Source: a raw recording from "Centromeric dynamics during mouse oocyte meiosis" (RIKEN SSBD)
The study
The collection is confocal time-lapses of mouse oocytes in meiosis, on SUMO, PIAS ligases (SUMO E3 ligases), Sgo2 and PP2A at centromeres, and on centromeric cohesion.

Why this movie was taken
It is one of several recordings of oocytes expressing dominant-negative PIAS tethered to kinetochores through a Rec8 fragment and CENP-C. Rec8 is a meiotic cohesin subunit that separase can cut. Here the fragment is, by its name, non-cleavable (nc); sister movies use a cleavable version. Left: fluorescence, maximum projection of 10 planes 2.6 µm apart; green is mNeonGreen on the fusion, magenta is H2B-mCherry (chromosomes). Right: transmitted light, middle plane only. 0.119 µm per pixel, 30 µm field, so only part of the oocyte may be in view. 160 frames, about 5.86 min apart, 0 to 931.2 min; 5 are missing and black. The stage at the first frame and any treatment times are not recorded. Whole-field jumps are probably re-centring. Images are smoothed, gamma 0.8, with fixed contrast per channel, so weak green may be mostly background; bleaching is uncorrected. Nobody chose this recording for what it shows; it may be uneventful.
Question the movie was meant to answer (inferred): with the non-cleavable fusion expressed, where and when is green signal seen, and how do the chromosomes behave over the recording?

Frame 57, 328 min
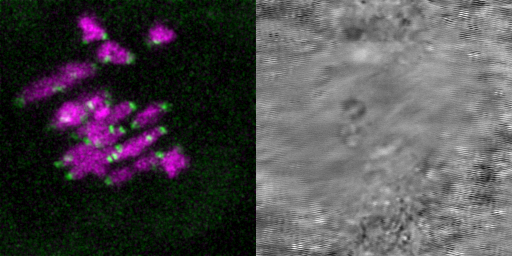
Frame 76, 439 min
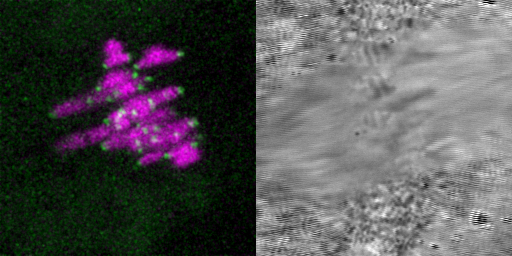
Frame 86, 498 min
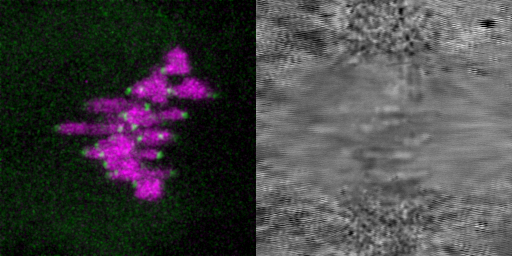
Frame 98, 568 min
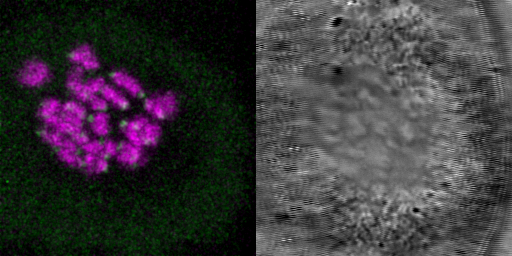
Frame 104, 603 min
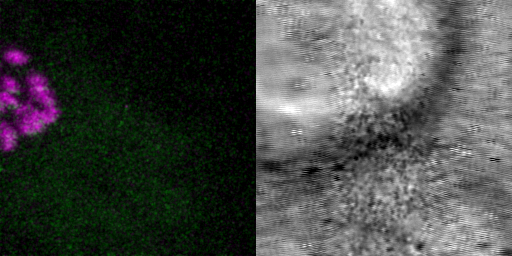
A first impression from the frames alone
Diffuse mNeonGreen appears in the cytoplasm while centromeric foci dim. The cytoplasm is nearly dark in this channel at 105 to 246 min. It gains a visible haze from about 300 min, which forms a surround with a darker spindle territory at 556 to 568 min. Over the later part of this period the foci fade. Bleaching alone predicts that both pools fall, so the opposite trends suggest release from centromeres, new fusion that cannot bind, or cleavage freeing the fluorophore. The rise could also be autofluorescence from organelles pushed out of the spindle, or a deeper stack position in the cell.

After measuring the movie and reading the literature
Green haze is not mainly released centromere protein
In this mouse egg cell a faint green haze grows around the spindle while the centromere dots fade, but the dots hold far too little protein to make the haze, and in the two cells whose dots faded most the haze did not grow, so the two are probably separate.

Several deciding tests cannot be run here: there is no uninjected oocyte, raw z-stack, FRAP or blot. What the haze is made of is therefore untested. What can be tested is whether it comes from the centromeres, and that largely fails.

Seen: during meiosis I a green-tagged fusion marks kinetochores as bright dots. In the main movie the haze doubles, from 9.9 to 21.2 display units between frames 24-32 and 85-98, while the median dot peak falls from 227 to 100. The rise starts earlier than stated, around 200-240 min, and the cytoplasm was brighter than the nucleus from the start.

The release idea makes a simple prediction: oocytes that lose most from their dots should gain most haze. They do not. By frames 60-70 dots had dimmed in 6 of 6 oocytes, but haze had risen in 4 of 6, and the two with the largest loss, L46 and L4, had none. The amounts also disagree: under assumed sizes, all dots together hold about 1/290 of the signal needed, and still only about 1/29 if a tenth of the cell brightened. Short-term changes are not opposed either. A small, diluted release remains possible.

Three sources remain. Known biology offers one: flavin autofluorescence in mouse oocytes follows mitochondria (PMC12835920), and mitochondria ring the meiosis I spindle (PMC6959240). The haze avoids the spindle, and a similar red haze exists, matching green in 60 of 60 main-movie frames but only 7 of 61 in L46. I put this at about 40%. Against it, red increases relative to green with time in several movies, so one fixed-colour source is not enough. New unbound fusion together with free H2B-mCherry would allow that (about 33%).

The third is the recording itself (about 24%). The images are maximum projections, smoothed and clipped at black. In simulation, simply having more planes in cytoplasm raises haze 1.43-1.55-fold. The observed rise is 2.1-fold, and less at 16-18 µm from the chromosomes, so projection and re-centring could make much of it. Level chromosome brightness argues against a depth change alone. Bleed-through into red is not fully excluded.

Other results that do not fit neatly: L4 starts with a strong haze that falls before the dots appear, and same-day oocytes differ about two-fold in noise-scaled haze.

Why the dots fade is unresolved; bleaching, turnover and dilution were not separated. The source paper was not found. These counts cover six oocytes only. The finding looks ordinary.

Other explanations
1. New fusion that cannot bind, with free H2B-mCherry as the red haze (about 33%). For: steady rise; red rises relative to green; haze varies between oocytes. Against: soluble proteins need not avoid the spindle, nor share a pattern; no rise in L4 or L46. Test needed: uninjected oocyte or translation block; not possible here.
2. Geometry, depth and maximum projection (about 24%). For: 1.43-1.55-fold rise simulated from plane count alone, frequent shifts, smaller rise at 16-18 µm. Against: chromosome red stays level, observed rise is 2.1-fold, early rise precedes edge entry. Needs the z-stack.
3. Release or cleavage from centromeres (about 2%). Against: dose, mass balance and timing, above. Across sampled late frames with foci falling, haze had no matching step: L46 frames 58-90 (75th percentile 7.6-14.1 with frame-to-frame scatter), L27 62-80 and main 86-100. A haze jump in L46 at frames 68-70 (7.6 to 14.1) coincides with foci reading 59 to 87, i.e. both rise, as a view change would give. Small release is not excluded.
4. Green bleed-through into red explaining the two-colour match. Not fully excluded: bright foci have R/G down to 0.057 in main and 0.005-0.112 elsewhere, below the haze slope of 0.24, but the lowest values may be specks. The matched-green test argues against it as sole cause in 3 movies, not in L15.
5. Pure noise (about 1%).

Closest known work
Nearest, PMC12835920 (opened, passages): label-free imaging of maturing mouse oocytes; FAD autofluorescence matches Mitotracker (r = 0.95 at GV), changes pattern after nuclear breakdown, and its discussion links maturation to increasing redox levels. Same: green-range cytoplasmic signal and a dark zone surrounded by mitochondria. Differs: no fusion, open pinhole, no red channel; passages read did not give an FAD fold-change to compare.
PMC6959240 (opened, passages): mitochondria encircle the MI spindle and then concentrate behind it. Same geometry; stained mitochondria, not autofluorescence.
PMC11095938 (opened, passages): mitochondria at the MI spindle periphery; dye staining.
PMC8629431 (abstract only): separase cleavage of centromeric REC8; relevant only to the release idea.
Left as new: nothing established; only that this haze follows a known organelle-like layout.

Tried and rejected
- Opposite trends as coupled exchange: 5-frame differences give +0.29 (main) and +0.03 to +0.46 (L15, L4, L27, L17).
- Autofluorescence as one fixed-colour source: came out against (matched-green red rises).
- Bleed-through test at foci: chromatin adds red; not decisive.
- L15 late mass balance discarded: its window lies in a re-centred region with very low haze (6.8).
- Noise-based gain scaling: suggestive only, blacks are clipped.
- Early haze in L4 falls from about 16 to 8-10 before foci appear, so not simple transfer to kinetochores; cause unknown and contrary to 'haze only rises'.
- Jump-by-jump haze changes: mixed signs, no single re-centring step explains the rise.
- In L17, foci recover late (86 at frames 85-98, 97 at 110-140) while haze stays high and no anaphase is seen in 16 sampled frames.
Correction to the first version: it called the red/green ratio steady; that holds within the main movie's middle period only. It also said L4 rose weakly; by windows it did not rise until later.

